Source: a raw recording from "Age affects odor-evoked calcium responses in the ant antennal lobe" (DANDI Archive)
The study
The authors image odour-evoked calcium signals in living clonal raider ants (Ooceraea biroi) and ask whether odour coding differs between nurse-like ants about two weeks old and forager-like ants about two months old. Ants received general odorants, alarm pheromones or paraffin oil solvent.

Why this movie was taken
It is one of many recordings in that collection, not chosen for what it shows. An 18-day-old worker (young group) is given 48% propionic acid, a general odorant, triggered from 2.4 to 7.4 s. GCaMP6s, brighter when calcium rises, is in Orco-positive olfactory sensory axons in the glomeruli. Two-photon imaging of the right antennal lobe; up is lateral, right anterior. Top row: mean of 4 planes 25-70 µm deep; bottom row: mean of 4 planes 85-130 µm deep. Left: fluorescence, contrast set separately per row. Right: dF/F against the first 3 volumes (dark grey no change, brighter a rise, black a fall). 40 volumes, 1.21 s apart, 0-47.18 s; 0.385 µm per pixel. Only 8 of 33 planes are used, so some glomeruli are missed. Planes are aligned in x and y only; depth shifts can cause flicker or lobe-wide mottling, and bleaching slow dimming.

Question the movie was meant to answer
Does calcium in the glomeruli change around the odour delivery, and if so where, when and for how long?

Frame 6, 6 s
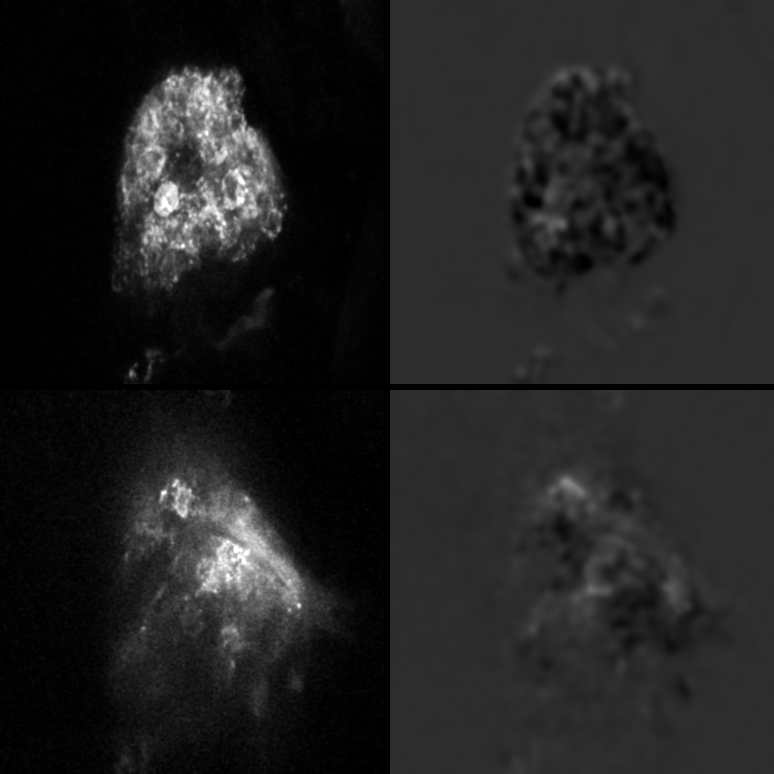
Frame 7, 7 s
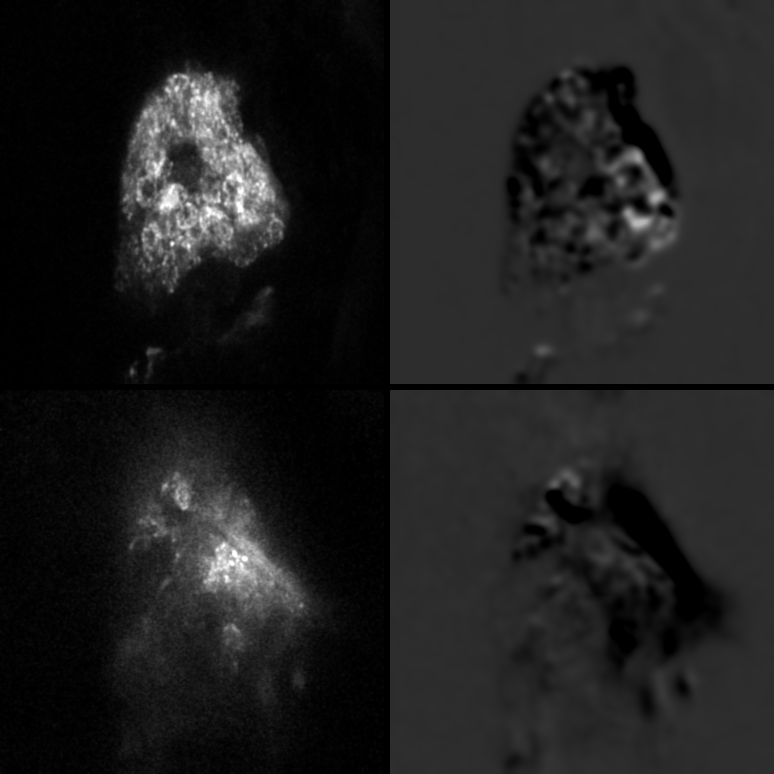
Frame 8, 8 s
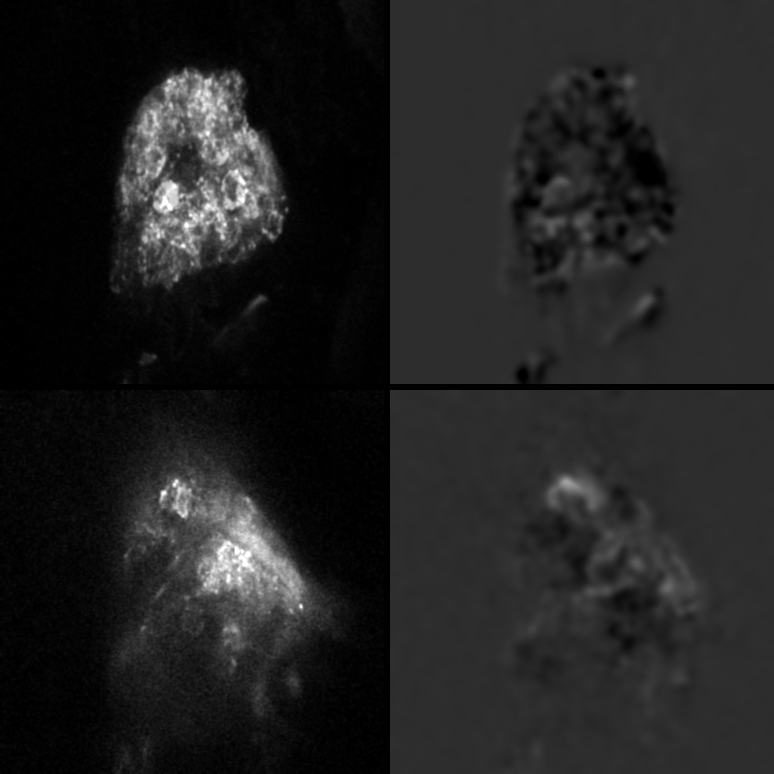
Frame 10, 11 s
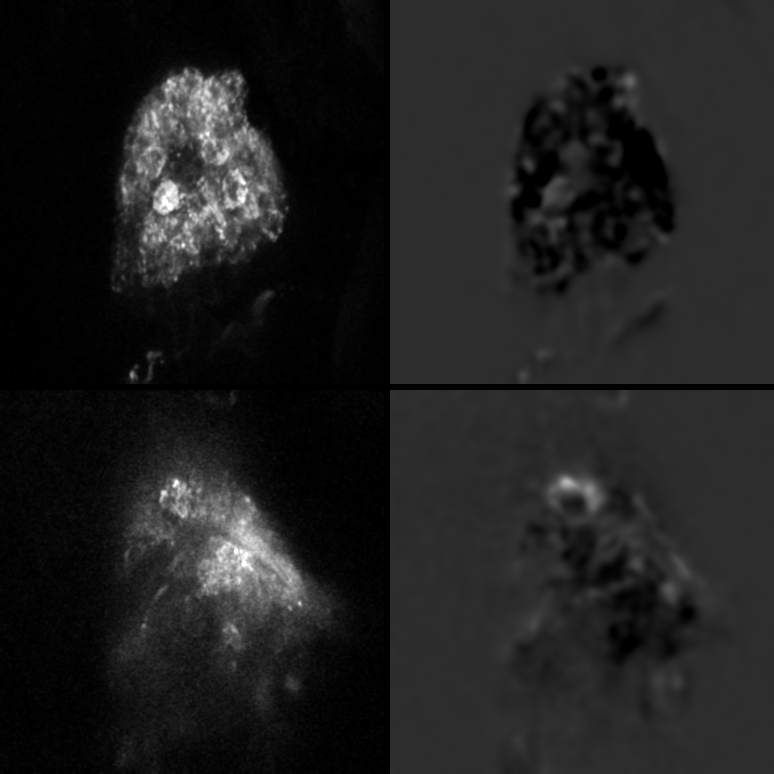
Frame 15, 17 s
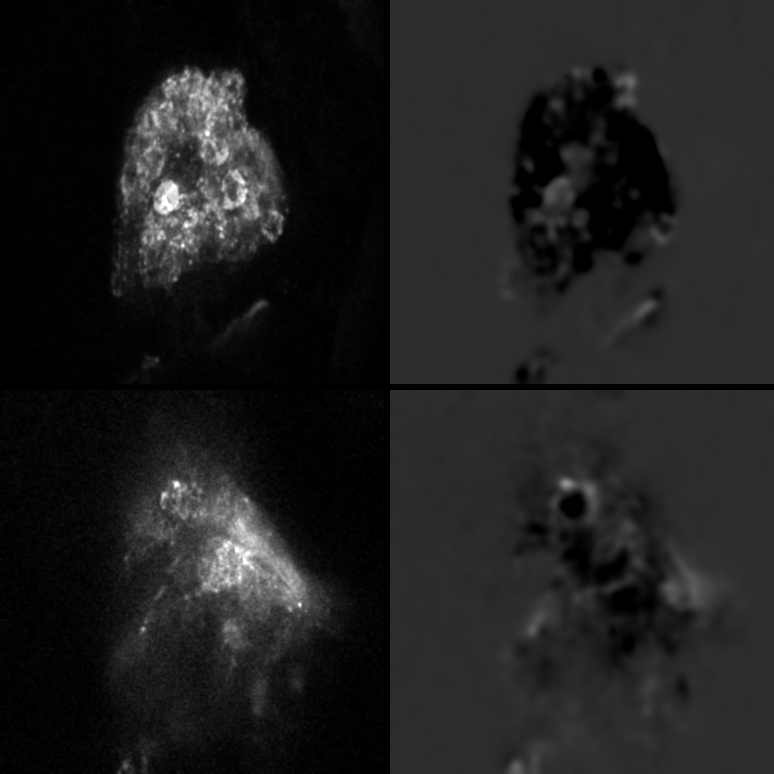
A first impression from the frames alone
Slow, broad, partly reversible loss of Orco-terminal signal that begins during the acid and reaches its trough over 10 s after it ends. Frames: the shallow terminals dim from about 6 s, reach about 28% below baseline near 19 s, and recover to about 15% below by 38 s. They return to the same level after the 36 s jump. Notes: a repeat acid recording from this ant matches in time and place, two other ants fall similarly, and two alarm pheromone recordings lose only about 10% and do not recover. Known: bleaching does not reverse under continued imaging. In flies, odours can close receptor channels open at rest, and GABA from local neurons can suppress sensory terminals. Inference: acid-sensing neurons without Orco, unlabelled here, could recruit local neurons that lower calcium across many Orco terminals; direct receptor inhibition, acid quenching of GCaMP or an acid-provoked depth shift are rivals. The late trough suits a slow process such as acid clearance better than direct receptor gating alone.

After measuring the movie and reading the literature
Acid smell slowly dims most ant smell terminals
In four of four recordings from three ants, propionic acid was followed by a slow dimming, by about a quarter, of most labelled smell-nerve endings near the surface of the antennal lobe, with partial recovery in about six of ten of the dimmed areas; the cause is untested.

No solvent, pH or calcium-insensitive control was available, so what follows is a signal loss linked to the acid trials, not a proven calcium drop.

After propionic acid, the shallow lobe of this young ant dims slowly: -7% at 6 s, -28% at 19 s, about -15% by 38 s. The broad fall occurs in four of four acid recordings from three ants, in 234 of 273 shallow tiles. In 194 of those 234, more than half of the fall comes after frames 5-7, so mostly after the acid ends; 142 of 234 recover by more than 5 points and 27 worsen. The lobe median recovers in four of four acid recordings and in neither of two pheromone recordings.

The limits matter. Pheromone recordings dim too, heptanol to about -23%, so part of the level is probably bleaching, and 12 of 38 fallen ketone tiles recover. Recovery with acid is patchy: it shrinks to 3-9 points when late-rising tiles are left out, is near zero in the deep row of ant B, and the late map resembles the trough map only modestly (r=0.42). The smaller, later deep fall holds in the main movie only.

Saturation, repeated frames and the choice of baseline do not explain the fall. Real depth jumps give the opposite balance between rows and negatively correlated maps. In the one ant tested twice, the trough map repeats (r=0.89) and one glomerulus is spared at the trough before sinking later. Yet only 8 of 33 planes are averaged, depth is uncorrected, and fine texture fails to recover in three of four acid recordings, so an acid-driven tissue shift keeps about 14%.

A fall in tonic calcium is the best single explanation (about 55%), whether neurons are silenced at the antenna or inhibited at their terminals. Acidified terminals dimming GCaMP are the main rival (about 23%): propionate acidifies fly nerve terminals. The spared glomerulus weakens this without excluding it. The first reader's route through acid-sensing non-Orco neurons is untested.

The nearest paper is the source itself, which reports a very small negative deflection to propionic acid in two glomeruli of young ants. Fly sensory axons show negative responses to acetic and propanoic acid in some glomeruli, and carpenter-ant lobes show slow decreases attributed to projection neurons. What remains new is the extent, the late trough and the patchy recovery. Solvent and dilution trials, a pH sensor with a calcium-insensitive protein, sensillum recordings and full depth alignment would settle it.

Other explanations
1. Intracellular acidification quenching GCaMP, about 23%.
For: propionate acidifies fly nerve terminals, which then regulate back (PMC4282566); the slow, partly reversible course fits.
Against: one mid-lobe glomerulus is spared at the trough in both ant A trials; no consistent surface-to-depth gradient, as ant B falls more in the deep row.
Not excluded: terminals may differ in pH change, or a calcium rise may mask it. Untested without a pH sensor.

2. Depth or tissue shift, about 14%.
For: depth is uncorrected and only 8 of 33 planes are averaged. Texture match drops to 0.72 at the main trough, below the pheromone recordings (0.83-0.94), and does not recover in the other three acid recordings. A reproducible acid-driven movement could give a repeatable map.
Against: real jumps (frames 31, 40) cut the deep mean to -47 and -42% with little shallow change, the opposite balance to the trough; jump maps correlate negatively with the trough map (-0.12 to -0.63); sharp structure persists.

3. Bleaching or illumination drift, about 5% for the recovering dip, likely for part of the level.
For: pheromone recordings lose 14-23%, and 68 of their 129 shallow tiles are below -10% at the same times.
Against: medians recover in 4 of 4 acid and 0 of 2 pheromone recordings.

4. Air or valve change, about 3%.
Against: same delivery in both pheromone recordings. Solvent not testable.

5. The first reader's route, acid-sensing non-Orco neurons acting through local neurons: a subset of the 55%. No measurement here separates it from silencing at the antenna.

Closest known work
Nearest: PMC11265976 (opened; source paper). Same: young O. biroi, same acid, negative deflection in Orco terminals. Differs: two glomeruli, called very small. Left as new: the extent over most of the shallow lobe (234 of 273 tiles), the late trough and the patchy recovery.

PMC5960692 (opened). Same: in Drosophila sensory axons, acetic and propanoic acid induced negative calcium responses in some glomeruli. Differs: fly; during the stimulus, sometimes followed by positive off responses, not a broad fall deepening after offset.

PMC2841603 (opened in part). Same: an ant (Camponotus fellah), 12% of responses to aliphatic odours were calcium decreases, usually slower than rises. Differs: attributed to projection neurons, minimum as late as about 1 s after offset; no carboxylic acid effect in the passages read.

PMC4994068 (opened in part). Same: GABA receptors at fly sensory terminals shape signals after odour offset. Differs: voltage sharpening after excitation by another odour, over seconds.

PMC4282566 (opened in part). Same: propionate acidifies insect nerve terminals, with later regulation. Differs: superfused propionate, larval motor terminals, no odour.

PMC13733831 (opened; nothing usable returned, abstract seen in search only): spontaneous activity in the developing ant olfactory system.

The 2023 Hart Cell paper, tried under an id recalled from memory, was not in the open collection. Not read.

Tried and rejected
- Processing as cause: saturated pixels are at most about 0.2% of a panel, fewer at the trough; no repeated frames; the fall survives a frames 2-3 baseline. Averaging 4 planes 15 um apart and showing 8 of 33 could still hide or create changes if tissue moved between sampled planes; not excluded.
- Recovery due only to late-rising patches: leaving out tiles that end above baseline keeps positive medians in 4 of 4 shallow acid rows, but smaller (+3.2 to +9.1).
- Depth jump as cause: jump maps correlate negatively with the trough map. A slow, small depth drift is not excluded.
- Strong excitation then after-suppression: in shallow acid rows change at frames 5-7 and at the trough correlate positively (0.25-0.61), so tiles that rose first are not those that fell most.
- A two-step fall near odour offset: hinted in main, repeat and ant C, but not in ant B, whose slope during the odour is steeper than after. Not claimed.
- Structure outside the lobe as illumination reference: too noisy.
- Baseline between trials (1552 and 1480 raw): trial order unknown and laser recalibrated, not interpretable.
- Late-rising patch at the upper anterior lobe, in both ant A acid trials and ant B: not pursued.
- First aim at the spared glomerulus hit the wrong spot; corrected in a check.

